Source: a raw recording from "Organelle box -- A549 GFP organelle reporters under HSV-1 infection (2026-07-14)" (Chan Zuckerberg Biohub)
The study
Live A549 human lung adenocarcinoma cells, each well carrying one GFP-tagged organelle marker, are left uninfected or given mCherry-tagged herpes simplex virus 1 (HSV-1) at MOI 3 and imaged on a spinning-disk confocal.

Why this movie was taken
It is one of 32 infected fields (wells C2, D2) filmed with this marker, alongside 18 uninfected fields (A2, B2), in a survey of organelles during infection. Nobody chose it for what it shows. This is an infected field, well C2. Top left: GFP labelled as EDC4 (P-bodies), but the name is doubtful; the pattern matches ATG101 (autophagosome formation sites) on other plates, so lines may have been swapped. Top right: label-free phase, one plane. Bottom left: viral mCherry, which reports infected cells, one plane. Bottom right: Hoechst (DNA), one plane. Seven frames, at 0, 3, 6, 9, 12, 15 and 18 h after virus was added; 0.351 µm per pixel. GFP is a maximum projection that may not span the cells' depth. Fluorescence has gamma 0.7 and fixed contrast; bright parts can saturate. There is no bleaching, drift or focus correction. Cells can move, divide or detach unseen between frames.

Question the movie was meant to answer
Do the GFP pattern, cell shape, nuclei and viral signal change over 18 h after virus is added, and if so when and in which cells?

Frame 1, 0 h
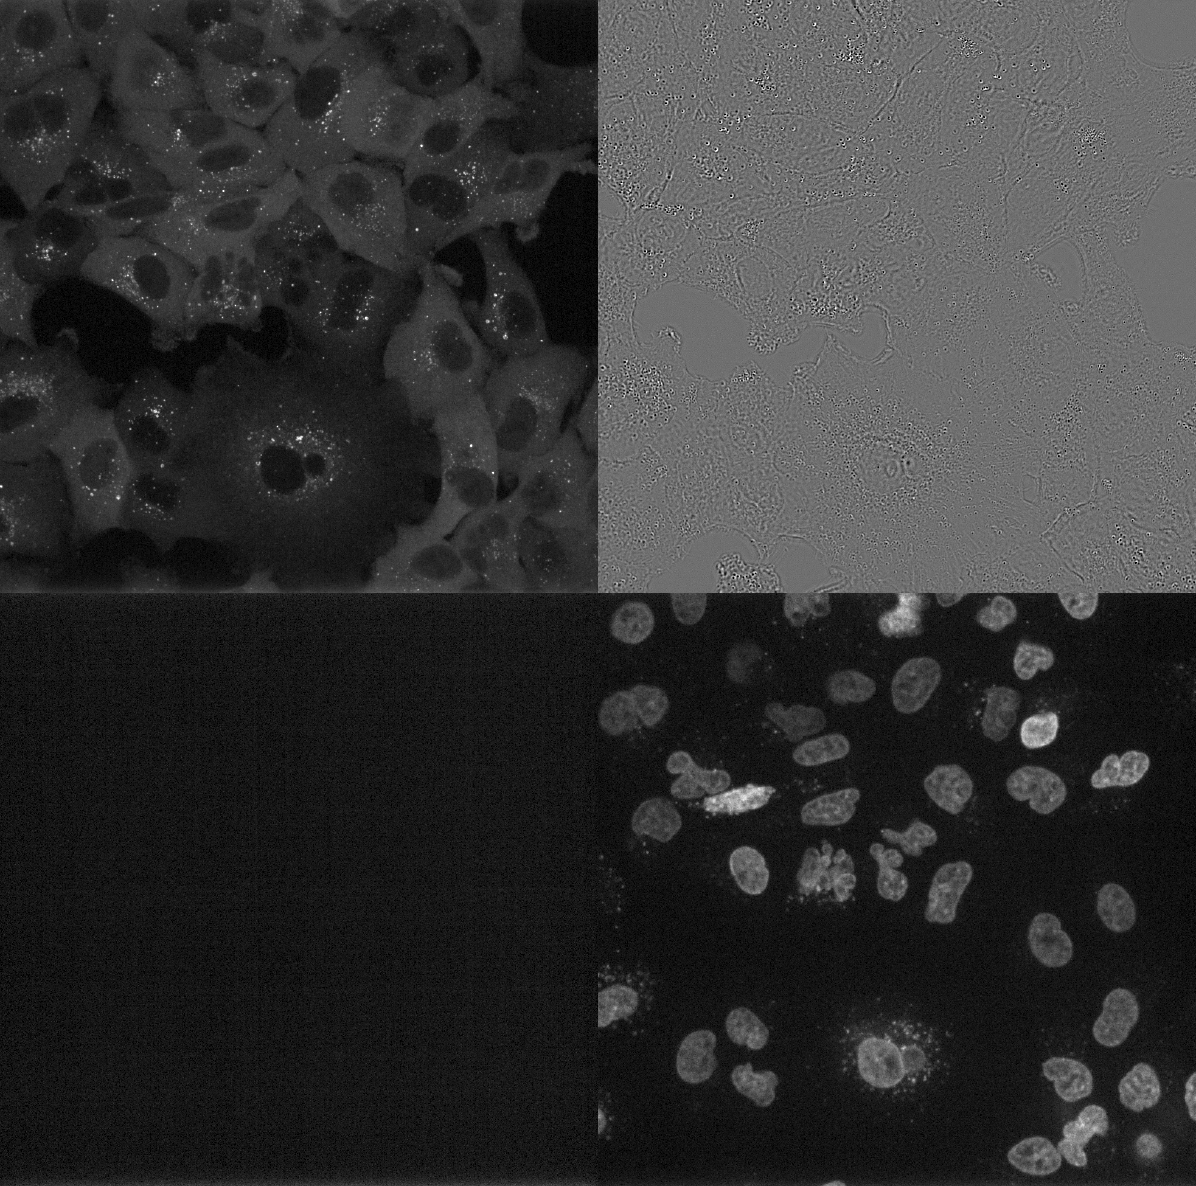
These A549 cells are lung epithelial tumour cells, still spread and attached as a patchy sheet with open gaps. The GFP protein sits diffusely in the cytoplasm, is largely kept out of the nucleus, and also gathers into small puncta, mostly around the nucleus. If it is EDC4, the puncta are P-bodies, where mRNA is decapped and stored; if it is ATG101, part of the ULK1 complex, they mark sites where autophagosomes begin. The perinuclear clustering alone cannot decide between them. Cytoplasmic Hoechst specks lie in a similar zone in several cells, notably the very large flat one, so some GFP dots might be lysosomal material or autofluorescence.

HSV-1 is known to deliver its genome to the nucleus, replicate there and take over transcription; its proteins also degrade host mRNA and restrain autophagy, so either marker could respond. No viral mCherry rises above background, as expected before viral gene expression has had time to build up; it does not show which cells have taken up virus.

This is therefore the baseline. Nuclei already vary: many are oval with textured chromatin, others are lobed or fragmented-looking, and the giant cell has a smaller nucleus beside its main one. Those irregularities predate any visible infection, probably reflecting the line's chromosomal instability, and should not later be credited to virus.

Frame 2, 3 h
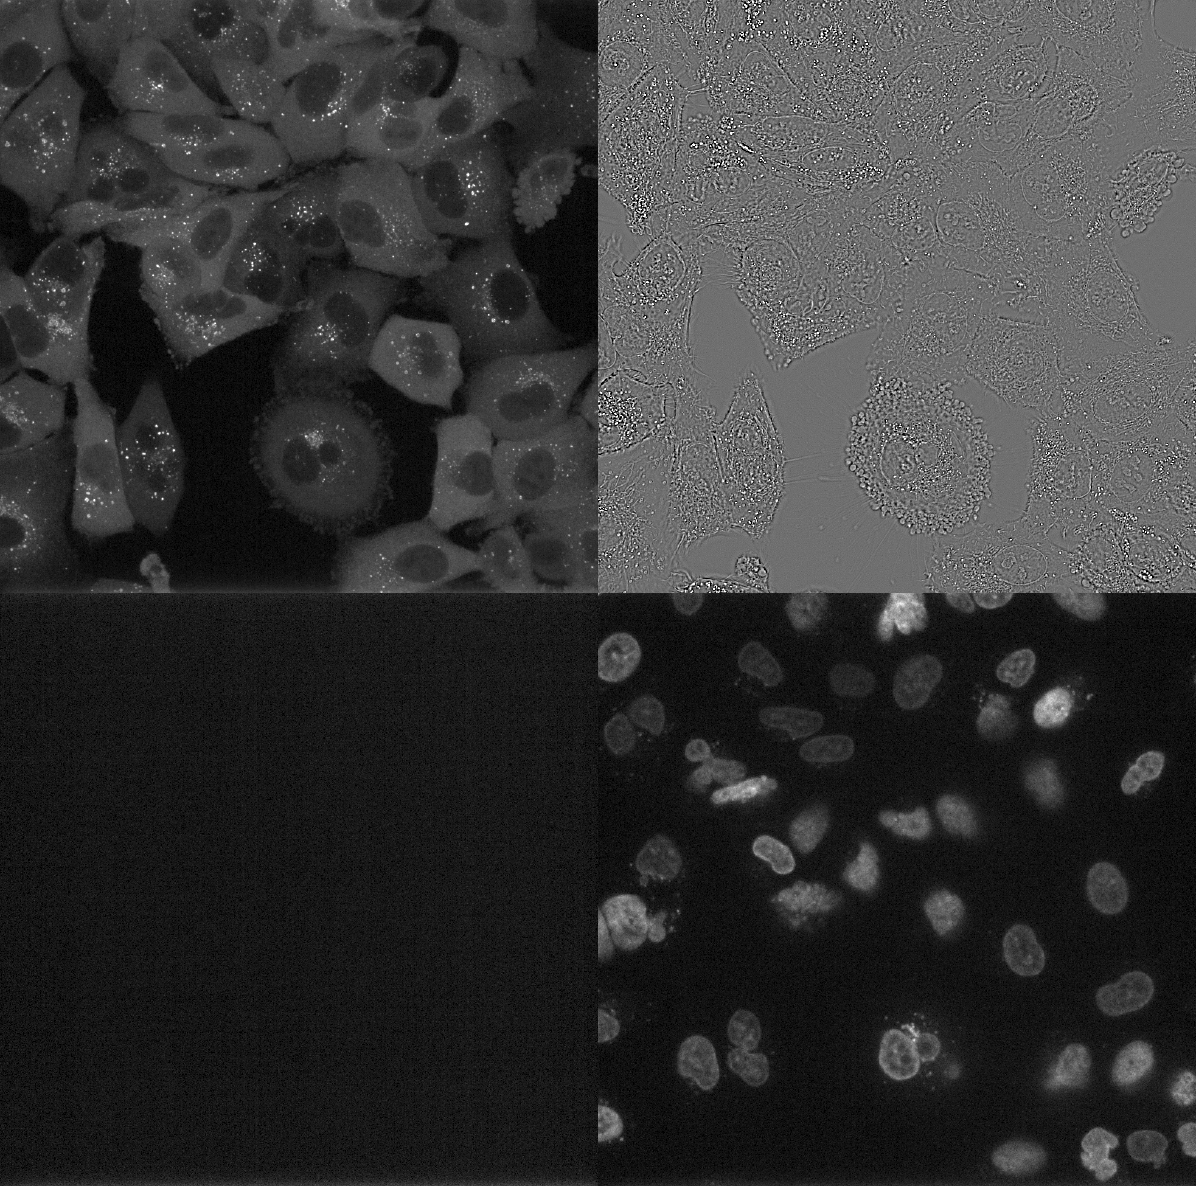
Some cells are pulling back from the gaps before any viral mCherry is detectable, although the field as a whole has lost only a few percent of its covered area. The giant cell shows it most: its wide, thin skirt has collapsed into a compact disc ringed with knobbly blebs, and a cell at the sheet's right edge is similarly shrunken and blebbed. Such a shape probably reflects actomyosin contraction outpacing adhesion; fine fibres near neighbouring cells look like retraction fibres. Three uninfected fields given the same imaging spread further over these three hours, so imaging stress alone is an unlikely cause. Entering virus or something else in the inoculum is more plausible, but this field cannot separate them.

The diffuse GFP looks brighter in many cells, plausibly because contracted cells are thicker in projection, not because they made more protein. Puncta look larger or brighter in several cells, but crowding could contribute. In the giant cell, puncta and Hoechst specks have gathered on one side of the nucleus as the cytoplasm shrank, keeping lysosomal overlap possible. Its chromatin now has a clearer rim; several other nuclei are blurred, probably lifted out of the single plane, so viral chromatin remodelling cannot be inferred.

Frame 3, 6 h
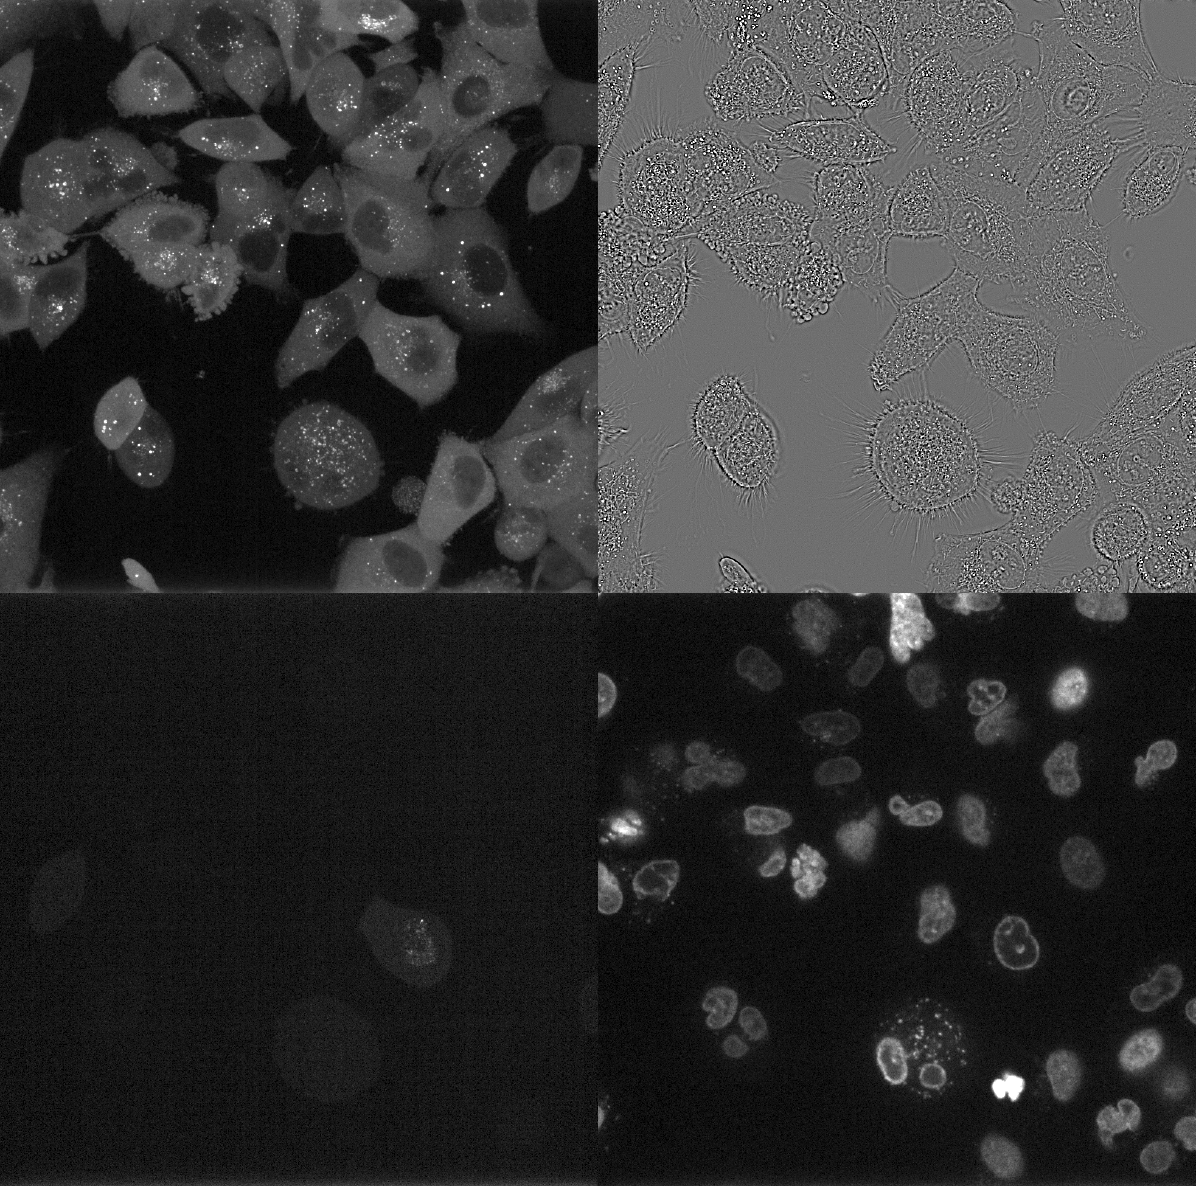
The sheet contracts across the field in these three hours, just as HSV-1 begins expressing its genes in a few cells. Covered area falls from about 80% to 60%, while nuclei drop only slightly in number, so shrinkage explains most of it. Two neighbouring spindle cells have rounded up on retraction fibres without clear mCherry. Uninfected fields kept spreading over the same period, so contraction probably follows exposure to the virus inoculum, although it does not track mCherry.

The polygonal cell above the giant cell now carries diffuse mCherry plus puncta over its nucleus, where Hoechst shows chromatin pushed to the rim around a darker interior. HSV-1 replication compartments are known to displace host chromatin this way (PMC6832731); the puncta could be sites of viral protein or capsid assembly, depending on what mCherry tags. The giant cell and a spindle cell at the left edge glow faintly and also have rimmed nuclei, so the giant cell's rim at 3 h may have been early viral remodelling. A compact body with intensely condensed DNA is probably a dying cell.

GFP puncta persist in mCherry-positive cells. In the giant cell they have scattered along with the Hoechst specks, perhaps through lost microtubule-based clustering, which keeps lysosomal overlap plausible.

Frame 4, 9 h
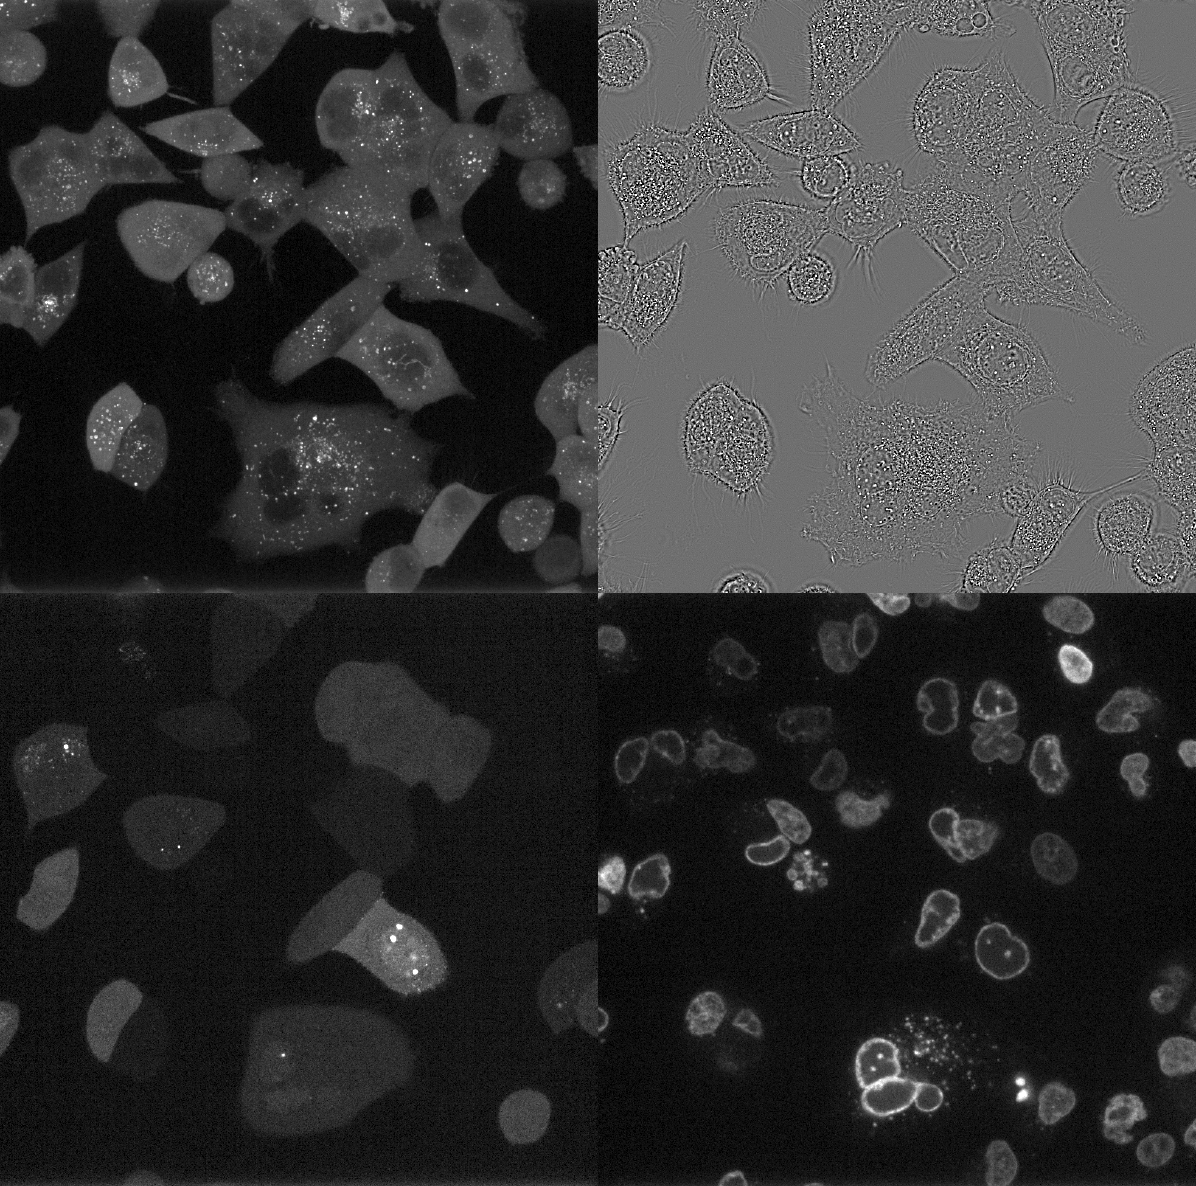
HSV-1 gene expression has spread from a few cells to about half of them, at very different levels: in the touching pair left of the giant cell, one cell carries much more mCherry than its partner. The polygonal cell is furthest along, with larger mCherry foci over a swollen, rim-stained nucleus, probably as replication compartments expand and viral protein accumulates. Newly positive cells, including its elongated neighbour, now have rimmed chromatin, while several mCherry-negative nuclei stay textured. Some positive nuclei also remain textured, so margination probably lags or varies with viral expression.

The giant cell has partly re-spread despite stronger mCherry, and its GFP puncta and Hoechst specks have regathered beside the nuclei, so its contraction and puncta scattering were reversible. It now shows two large nuclei and a small one, all rim-stained, perhaps because flattening brought a hidden nucleus into the plane. Its mCherry is already higher in these nuclei than in the cytoplasm, with one bright focus, as expected if the tagged protein is imported or retained there.

GFP puncta persist, but the polygonal cell adds curved GFP strands around its nucleus, perhaps on remodelled membranes. A rounded mCherry-negative cell's nucleus has broken into small bodies, suggesting apoptosis.

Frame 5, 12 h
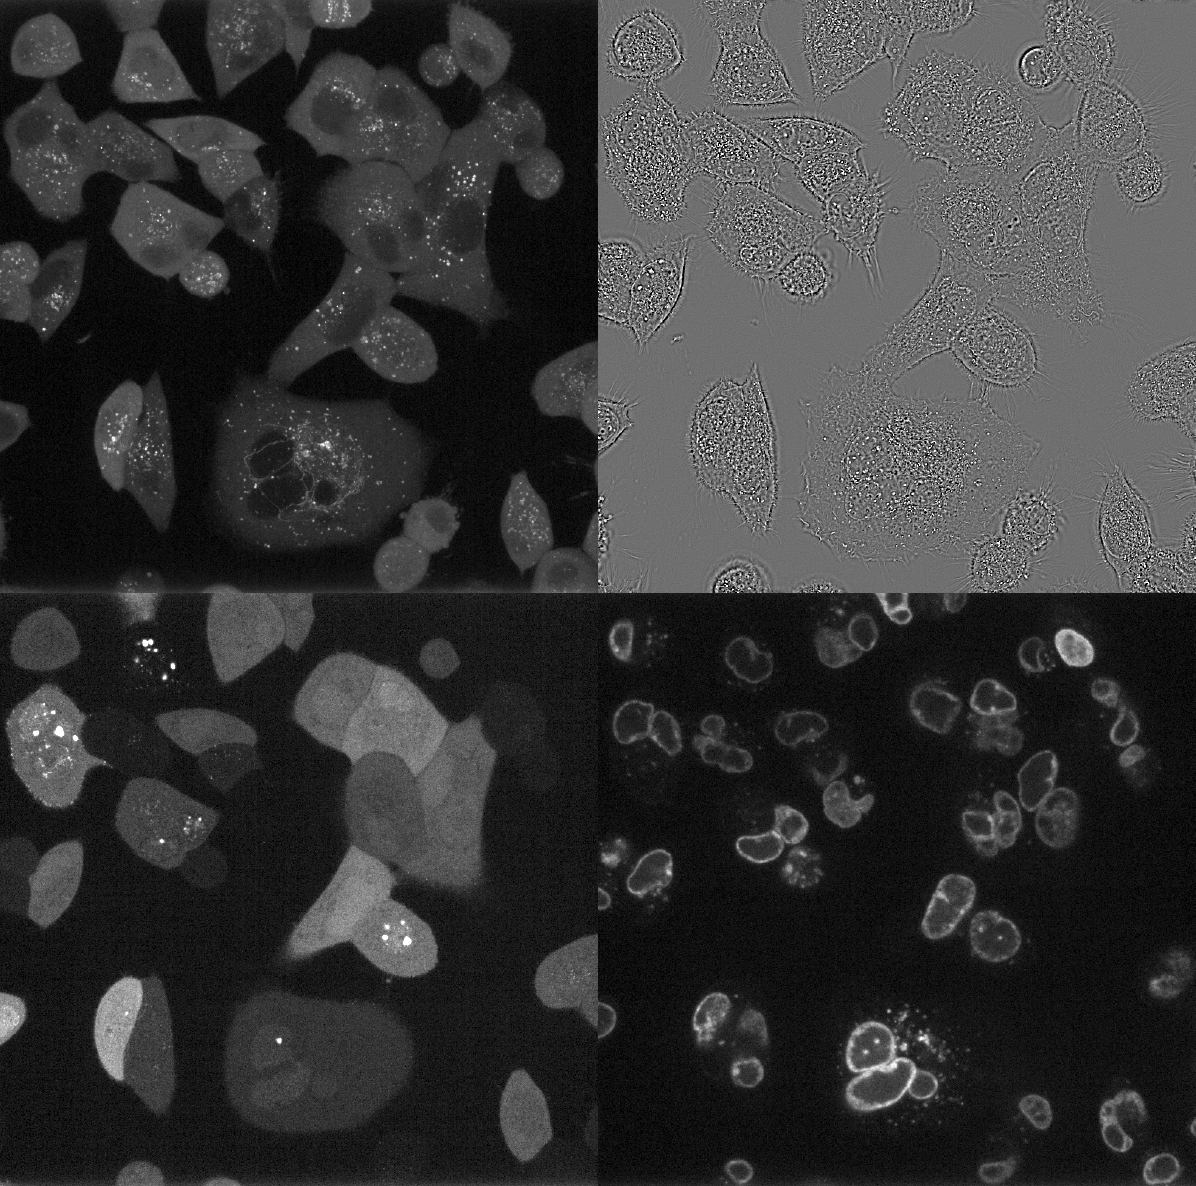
HSV-1 gene expression now reaches most cells, but viral protein is handled in different ways. In the central sheet, mCherry has risen strongly yet stays diffuse, and the elongated cell outshines its polygonal partner without forming foci. An upper-left cell does the reverse: bright foci over its rim-stained nucleus, with almost no diffuse signal. Foci therefore do not simply follow total mCherry, perhaps because of assembly stage or a mixed viral stock. Rimmed chromatin has spread too, consistent with wider nuclear takeover.

GFP strands now outline the giant cell's nuclei, although its mCherry remains low, while the polygonal cell has rounded up and lost its strands. They are probably transient membrane-associated structures, easier to reconcile with ATG101 than with P-bodies, but not proof. Most sheet cells remain spread, so high expression does not yet mean detachment.

The cell with the fragmented nucleus now glows faintly, so its earlier lack of mCherry did not exclude infection.

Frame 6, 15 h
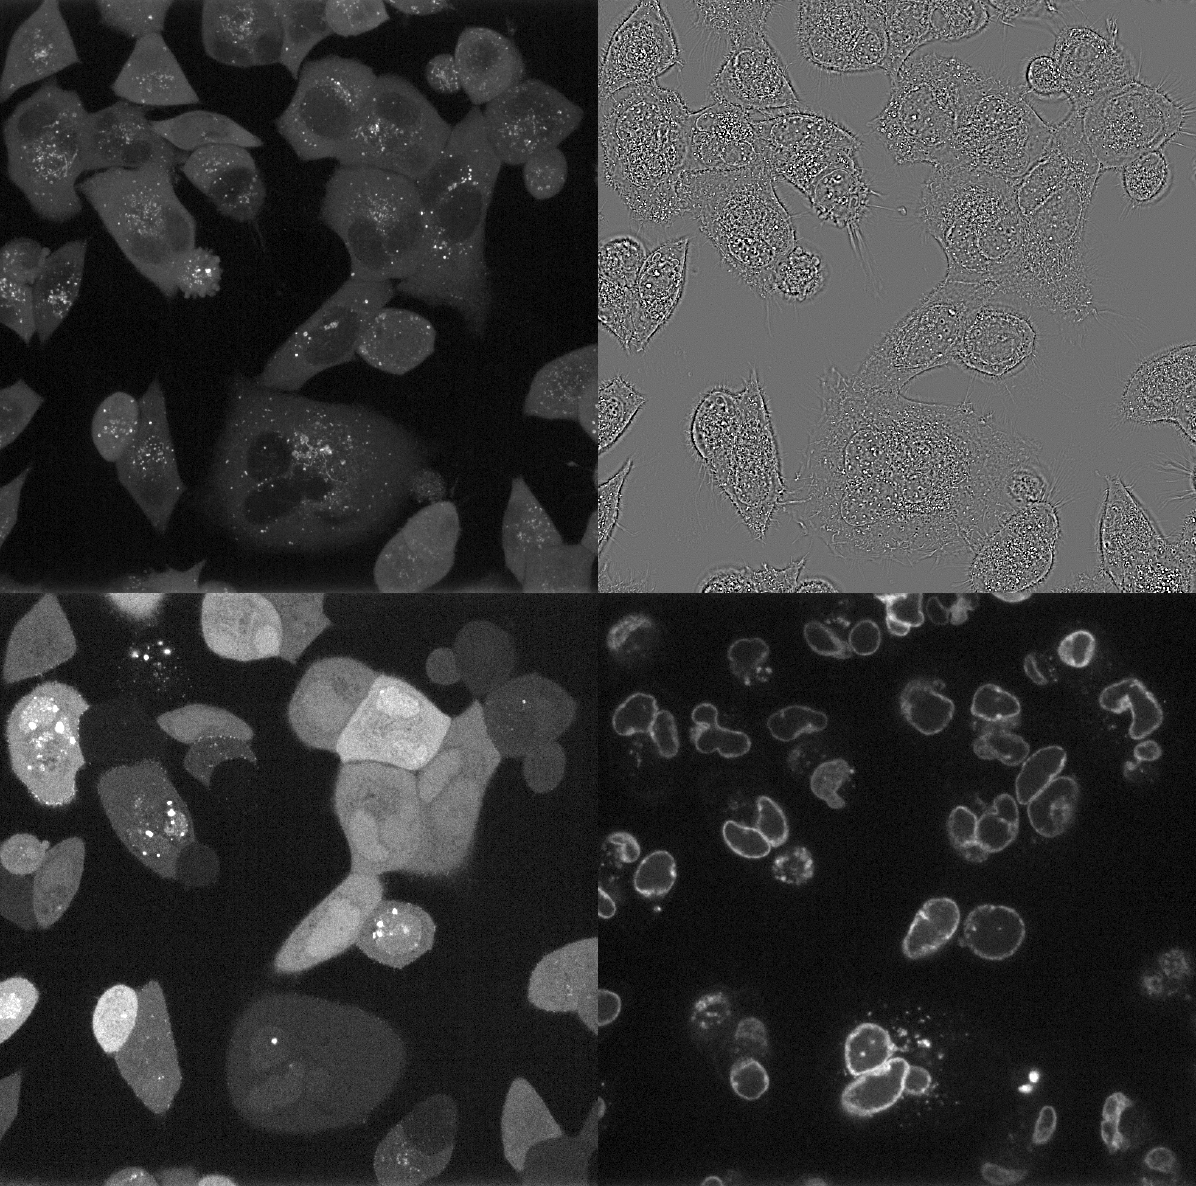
HSV-1 protein is still building up, and in the central sheet diffuse mCherry now clearly fills several nuclei more strongly than the surrounding cytoplasm, as the giant cell's nuclei already did at lower levels. The foci-bearing cells are at a different stage or handle the protein differently: the polygonal cell's nucleus has swollen further behind a thin chromatin rim, and it and the far-left cell have small mCherry puncta along their edges. Rows of puncta also line the contacts beside the upper spindle cell and between the far-left cell's dim neighbour and the foci-bearing cell below it. These could be particles reaching or sticking to the surface, but the tag is unknown. The giant cell lags, with one persistent nuclear focus and low diffuse signal.

The giant cell has lost its perinuclear GFP strands but kept its puncta, supporting transient structures without settling the marker's identity.

Cell fates diverge. The brightest cell of the lower-left pair has rounded, while the central sheet stays spread. The cell with the fragmented nucleus is now blebbing with little mCherry, which strengthens the case for apoptosis but not for virus as its cause.

